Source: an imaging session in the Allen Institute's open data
# When the mouse stops, upper VIP cells stop and deep ones carry on

A mouse takes a few slow steps and halts. In its primary visual cortex, the VIP interneurons nearest the surface lose half their extra activity in under a second. VIP cells about 150 µm further down take roughly ten seconds, and one of them is more active after the walk than during it. Walking excites both groups, so a simple comparison of walking and rest would suggest one uniform population. The difference lies in the timing.

The upper cells hold a second surprise. Although walking is their strongest drive here, a few seconds of the right film can take most of that drive away while the mouse keeps moving. Both observations come from one session in one animal, and the deepest group contains only 12 cells.

## The circuit and the experiment

VIP cells, named for the vasoactive intestinal peptide they make, are inhibitory neurons concentrated in the upper cortical layers. Other work has shown that they mainly inhibit somatostatin interneurons, which inhibit the dendrites of pyramidal cells (Pfeffer et al., 2013). Active VIP cells can therefore lift a brake on the cortex. Locomotion recruits them, partly through acetylcholine from the basal forebrain (Fu et al., 2014). Somatostatin cells inhibit them in return, and high-contrast gratings suppress many of them (Millman et al., 2020). VIP cells thus sit where the animal's state meets the visual scene.

Here a male mouse, about 15 weeks old and expressing the calcium indicator GCaMP6f in VIP cells, watched films for 76 minutes at the opening stage of an Allen Institute learning study. It had no task. It saw 55 films once each, and midway through it saw one 81-second film 20 times in a row. Its head was fixed above a disc that it could turn freely. It walked for 17% of the time, in 50 bouts, at a median of only 2.8 cm/s.

Eight planes, each 400 µm wide, were imaged about 9.5 times a second. They yielded 103 cells with clear signals: 68 **upper** cells at 46–150 µm below the surface, 23 **middle** cells at 202 µm, and 12 **deep** cells at 240–296 µm. These depths span roughly layers 1 to 3. The two planes below them held mostly faint copies of upper cells and are left out. Activity is given as ΔF/F, the rise in a cell's fluorescence over its own baseline once the surrounding background is removed; a value of 1 is a doubling.

## A slow walk recruits every cell

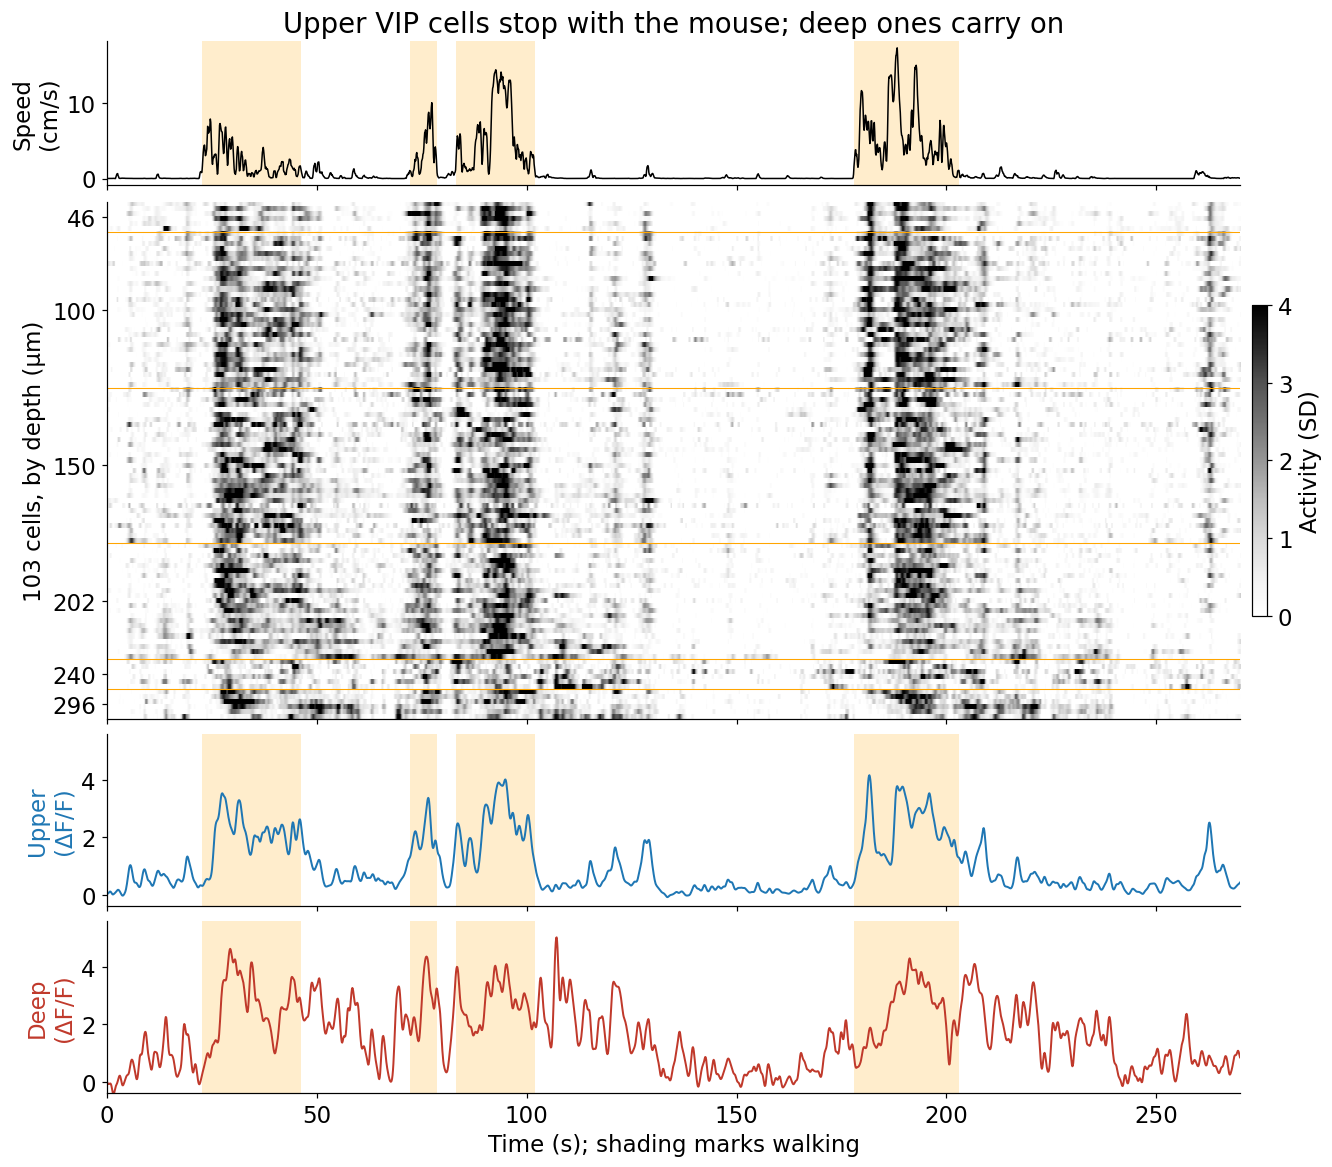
The figure shows four and a half minutes of the session, with one row for each cell. Each walk darkens nearly the whole column. Across the session, all 103 cells were more active during walking than at rest, each by more than chance alignment would allow. None was suppressed. The median rise was about 1.6 ΔF/F in the upper and middle groups. Deep cells were so faint at rest that their ΔF/F scale is only approximate, and the size of their rise cannot be compared with the others.

Very little movement was needed. Isolated twitches of the disc lasting under a second, 28 in all, raised the upper cells by about a sixth of the walking response. The upper cells did not reliably anticipate a walk: in the second before the disc first moved, they were above their earlier level at just 11 of 22 starts. One to three seconds afterwards they were above it at 21.

The cells largely acted as one. A single shared fluctuation accounted for half of their variance. Even at rest, upper cells more than 300 µm apart were nearly as correlated (0.27) as neighbours within 50 µm (0.31). A widely broadcast input, such as acetylcholine, is the likely cause. This much agrees with earlier work.

## The response outlasts the walk more at greater depth

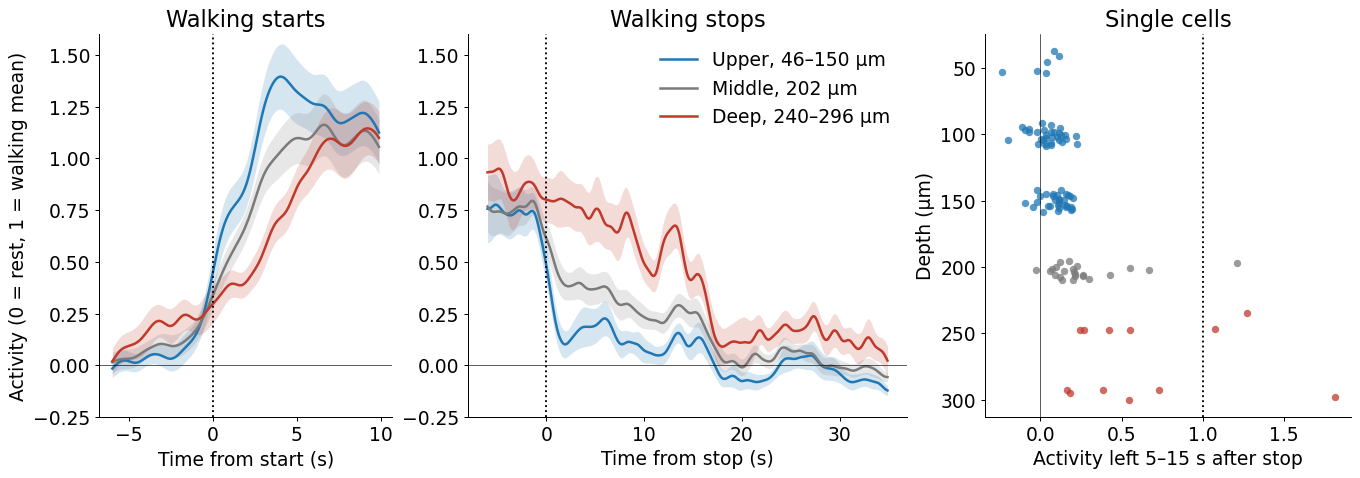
The curves average 22 starts and 21 stops that had at least 40 seconds without a walk before or after them; the bands show standard errors. After a stop, upper cells fell to half their preceding level in 0.5 s. Middle cells took 2 to 4 s and deep cells about 11 s, with a 95% interval of 5 to 17 s. By 20 s most of the excess had gone at every depth. Starts showed the same order, with half-rise times of 0.8, 1.8 and 3.4 s, although those estimates overlap.

Between 5 and 15 s after a stop, with the mouse still, the median upper cell retained 8% of its walking response. The median middle cell retained 20%, and the median deep cell 48%. Twelve cells kept more than a third: none of the 68 upper cells, 4 of the 23 middle cells and 8 of the 12 deep cells. The rank correlation between depth and retained activity was 0.66. Middle and deep cells together outlasted upper cells at 19 of the 21 stops. Lingering was also a lasting trait of individual cells, whose values in the first and second halves of the session correlated at 0.82.

Slow calcium clearance does not explain this. Individual transients in the 12 lingering cells fell by half in about 0.5 s, against 0.6 s in upper cells. Their afterglow consisted of fresh bursts. Fidgeting does not explain it either, since deep cells retained 45% and upper cells about 5% when the disc was almost perfectly motionless. The difference appeared during both the repeated film and the films shown once. The background around the deep cells lingered too, but its afterglow was only about a seventh the size of theirs.

Deeper cells were dimmer, but among cells of similar brightness the middle and deep ones still retained 20%, against 8%. The focus apparently drifted: about half the cells changed more than twofold in brightness, and nearly all the deep ones faded. Yet deep cells outlasted upper cells early, midway and late in the session. One bias remains. Only the more active deep cells could be seen, so two in three may overstate how common lingering is down there.

The afterglow also reflected how much the mouse had just walked. In the deep group it grew with the time spent walking in the preceding 30 s (rank correlation 0.68, the highest of several spans), and it was twice as large after the longer walks as after the shorter ones. Upper cells showed no such relation (0.04). Over a whole preceding minute the relation faded to 0.21, so the deep cells behave like a leaky tally of recent movement.

What keeps them going? In other mice, cholinergic axons in cortex quieten slowly after a walk, in step with the pupil, while noradrenergic axons quieten quickly (Reimer et al., 2016). Interneuron subtypes also differ in their acetylcholine receptors and in how brain state affects them (Bugeon et al., 2022). A reasonable guess is that deep VIP cells follow the slow tail of arousal, while upper cells need an additional input that ends with the movement. Neither the pupil nor any transmitter was measured for this account. If deep VIP cells disinhibit their neighbours, part of the cortex would stay in its walking mode for many seconds after the animal has stopped.

## One deep cell prefers the aftermath

The most extreme of the 103 cells lay at 296 µm. In the first five seconds of a walk, when the typical upper cell had already reached its full walking level, this cell had reached only a tenth of its own. Between 5 and 15 s after a stop, its response was 1.8 times its average response during walking, with a 95% interval of 1.3 to 2.3. Alternate stops gave 1.7 and 1.9, so no single event made the result. The slow start accounts for part of that ratio, since the cell reached about 1.4 times its average once the mouse had been walking on and off for 20 s. But it was also more active after the stop than just before it at 16 of the 21 stops.

Three other cells, at 202 and 240 µm, were about as active after walks as during them, at 1.1 to 1.3 times. They too started slowly. These four cells correlated with one another at 0.3 to 0.5, despite lying in three different planes, and at only about 0.3 with the average of all the upper cells.

A fading input alone cannot readily make a cell more active after a stop. One possibility is that the extreme cell receives slow excitation together with fast inhibition tied to movement, and is released when the movement ends. The late cells might be a molecular subtype, or simply the far end of a continuum. The recording cannot tell which.

## The cells favour the same moments of a film

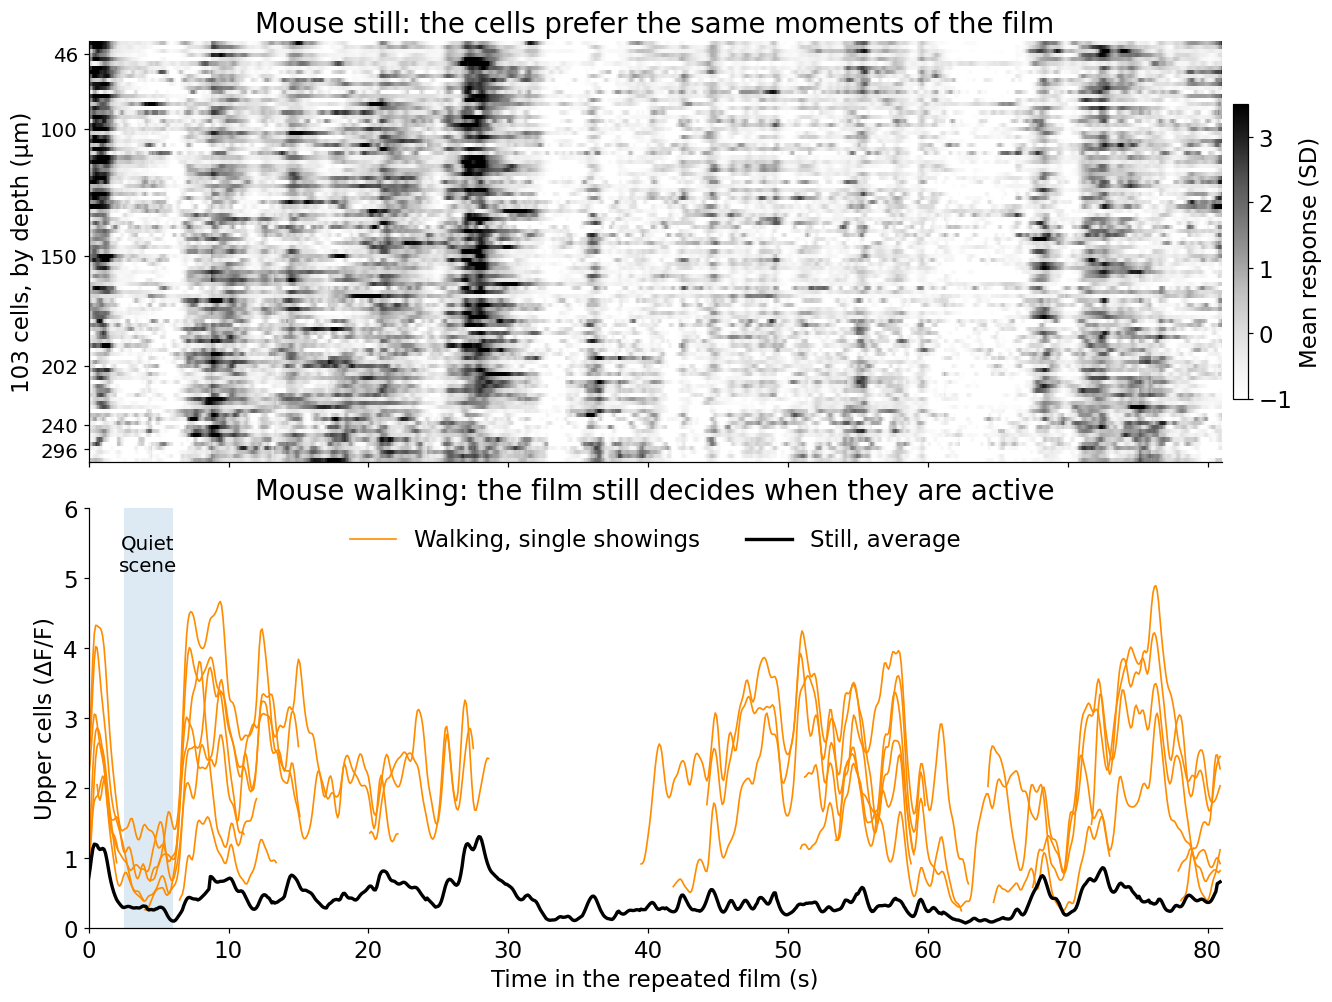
The top panel shows each cell's average response to the repeated film while the mouse was still. Of the 103 cells, 99 followed the film more consistently than chance, including all 68 upper cells. Averages of odd and even showings correlated at a median of 0.66 in upper cells, 0.45 in middle cells and 0.42 in deep cells. Upper cells kept part of their advantage over middle cells at matched brightness. The deep cells' low score may reflect only their faint signals, since upper cells given as much noise scored 0.43.

The responses form vertical stripes. Many cells rose together in the first second, near 27 s and near 72 s, and fell quiet together near 34 s and 63 s. One common time course carried 57% of the repeatable film response, and the next largest pattern carried 9%. Every cell's response correlated positively with the average of the upper cells, so no opposing team filled in the gaps. A few were nonetheless individualists. One cell at 150 µm responded mainly near 20 s and 30 s. It was highly repeatable (0.74) but barely resembled the common pattern (0.21).

Some light from the screen reached the detector. Once it was subtracted along with the background, it could not account for these responses: 97 cells remained reliable when its last traces were removed. The stray light also gave a rough record of screen brightness. Across more than 250 sudden brightenings and dimmings in the films shown once, upper cells changed by only about 0.1 ΔF/F or less on average. Overall brightness is therefore not the main thing they follow.

A common time course is what one would expect if VIP cells pool input from many differently tuned neighbours, or share the same inhibition. They would then report some broad property of the scene, perhaps its contrast or motion. The film's pictures were unavailable, so that property remains unknown. Arousal evoked by particular scenes could also contribute, since walking itself was weakly tied to the film.

## A scene can remove most of the walking response

The bottom panel of the same figure shows the upper cells on the occasions when the mouse walked during the film. Walking did not lift them to a plateau. Between 2.5 and 6 s, a stretch picked by eye and marked as the quiet scene, they averaged 0.9 ΔF/F during walking. Between 7 and 10 s they averaged 2.8. Relative to stillness at the same moments, walking added 0.6 in the first stretch and 2.3 in the second, a difference of almost fourfold. The effect was smaller in the quiet scene in 63 of the 68 upper cells. On the three showings when the mouse walked straight through, the cells recovered in under a second, always about 6.5 s into the film.

The mouse did walk somewhat more slowly in the quiet scene. At comparable speeds of about 5 cm/s, however, the two stretches still gave 0.9 and 3.4, in the few seconds of data available. A briefer dip came near 70 s, where walking added only about 0.9. Across the film, the moment being shown predicted upper-cell activity during walking about as well as recent speed did, with correlations of 0.55 and 0.59. A weak response in the still mouse did not in general mark such a dip, however. Outside the opening example, walking added about 1.6 both at the fifth of moments that drove the still mouse's cells least and at the fifth that drove them most.

Walking did enlarge the rapid, film-locked fluctuations of the upper population, about as much as it raised the cells' overall fluorescence. They were 2.1 times larger, with a 95% interval of 1.7 to 2.6, or about 1.5 times without the film's first ten seconds. They grew in 62 of the 68 upper cells, with the middle half of cells gaining 1.7- to 3-fold, and in 20 of the 23 middle cells. The deep cells showed no consistent amplification, with a median factor of 1.0, though their signals were noisier. Nor was the change a pure scaling. Near 57 s, a moment that drew little response in the still mouse (0.35) drew a large one during walking (2.5). The indicator's nonlinearity may exaggerate all these gains relative to spiking, and changes in gaze or pupil size could contribute.

The mutual inhibition between VIP and somatostatin cells offers a likely mechanism for the dips. Walking would push VIP cells towards firing, while a scene that strongly drives somatostatin cells would push them back. Millman and colleagues found the matching behaviour with gratings: VIP cells preferred low contrast, and somatostatin cells high. A scene that simply withdraws excitation would look the same here, however. In either case, the upper cells' signal during a walk can change threefold within seconds, according to what is on the screen, and any disinhibition they supply presumably rises and falls with it.

## Ten cells report walking, but the film takes many more

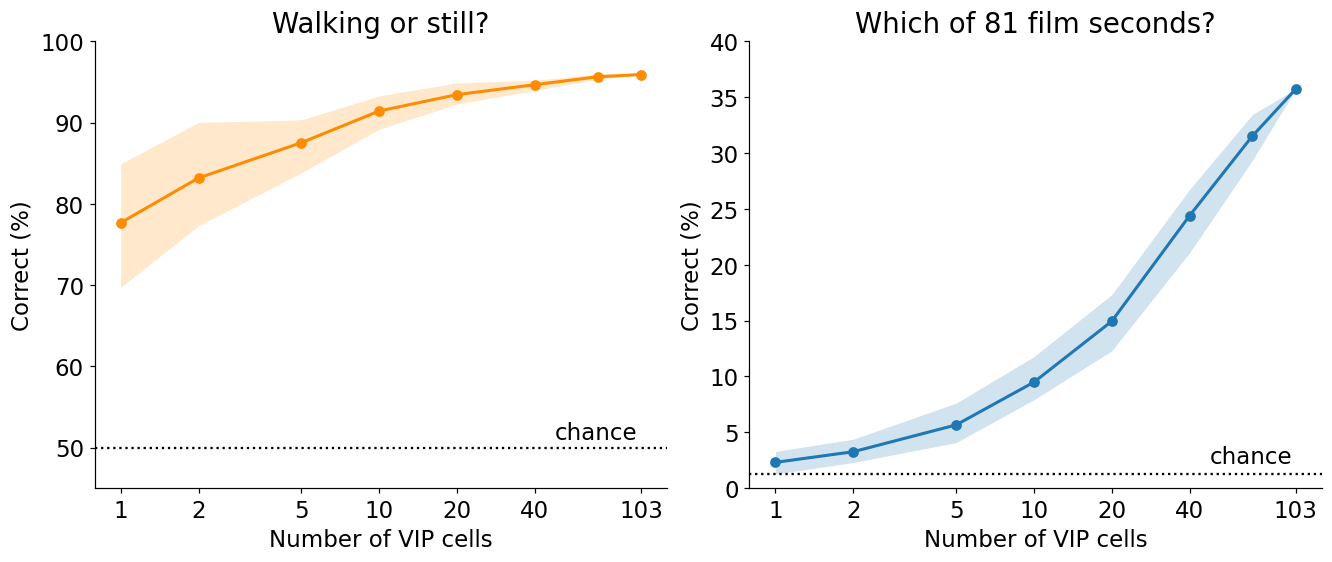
The curves show how well one second of activity identifies behaviour or film position, tested on stretches of the session that the readout had not seen. The bands span most random choices of cells. A typical single cell distinguished walking from stillness 78% of the time, against a chance level of 50%. Ten cells reached 91%, and all 103 reached 96%.

Identifying which of the film's 81 seconds was showing to the still mouse is a much harder question, and it took far more cells. Chance was 1.2%. Ten cells scored about 10%, forty scored 24%, and all 103 scored 36%, with no ceiling in sight. Allowing an error of one second raised the score to 54%. An equal number of patches without clear cell signals scored only 2%, so stray light was not supplying the answer. The 68 upper cells alone did almost as well as the whole population, at 35%.

This result limits the picture of VIP cells as a single voice. Their average activity identified the film second only 3 to 4% of the time, and removing that average left the score at 36%. The detail lay in the smaller differences between cells. Those differences partly survived a change of state, because a readout built on the still mouse scored 27% in the walking mouse. Probably each cell adds a bias from its own local inputs to the broadcast signal. Whether its targets use that detail or average it away is unknown.

## Twenty showings produce little habituation

VIP cells are known to respond much more to novel images than to images made familiar over days of training (Garrett et al., 2020). Twenty-seven minutes of one film had no comparable effect, although whether the mouse had seen it on an earlier day is unknown. In the still mouse, upper cells averaged 0.41 ΔF/F over the first five showings and 0.36 over the last five, with no trend across the twenty (rank correlation −0.03). Their activity during walking was about 2 before, during and after the repeats.

There was one hint of a familiarity effect. Resting activity was a little lower during the repeated film, at 0.40, than during the ever-changing films before and after it, at 0.47 and 0.51. Different film content could explain that equally well, and the drifting focus makes small slow changes hard to trust. A strong effect of familiarity on these cells may need more time, sleep or a task.

Without any task, then, the VIP cells of this mouse differed with depth in what they reported. The upper cells combined present movement with the present scene, second by second. Many of the deeper cells went on signalling for ten seconds or more that the animal had recently been on the move, and more strongly after a longer walk.

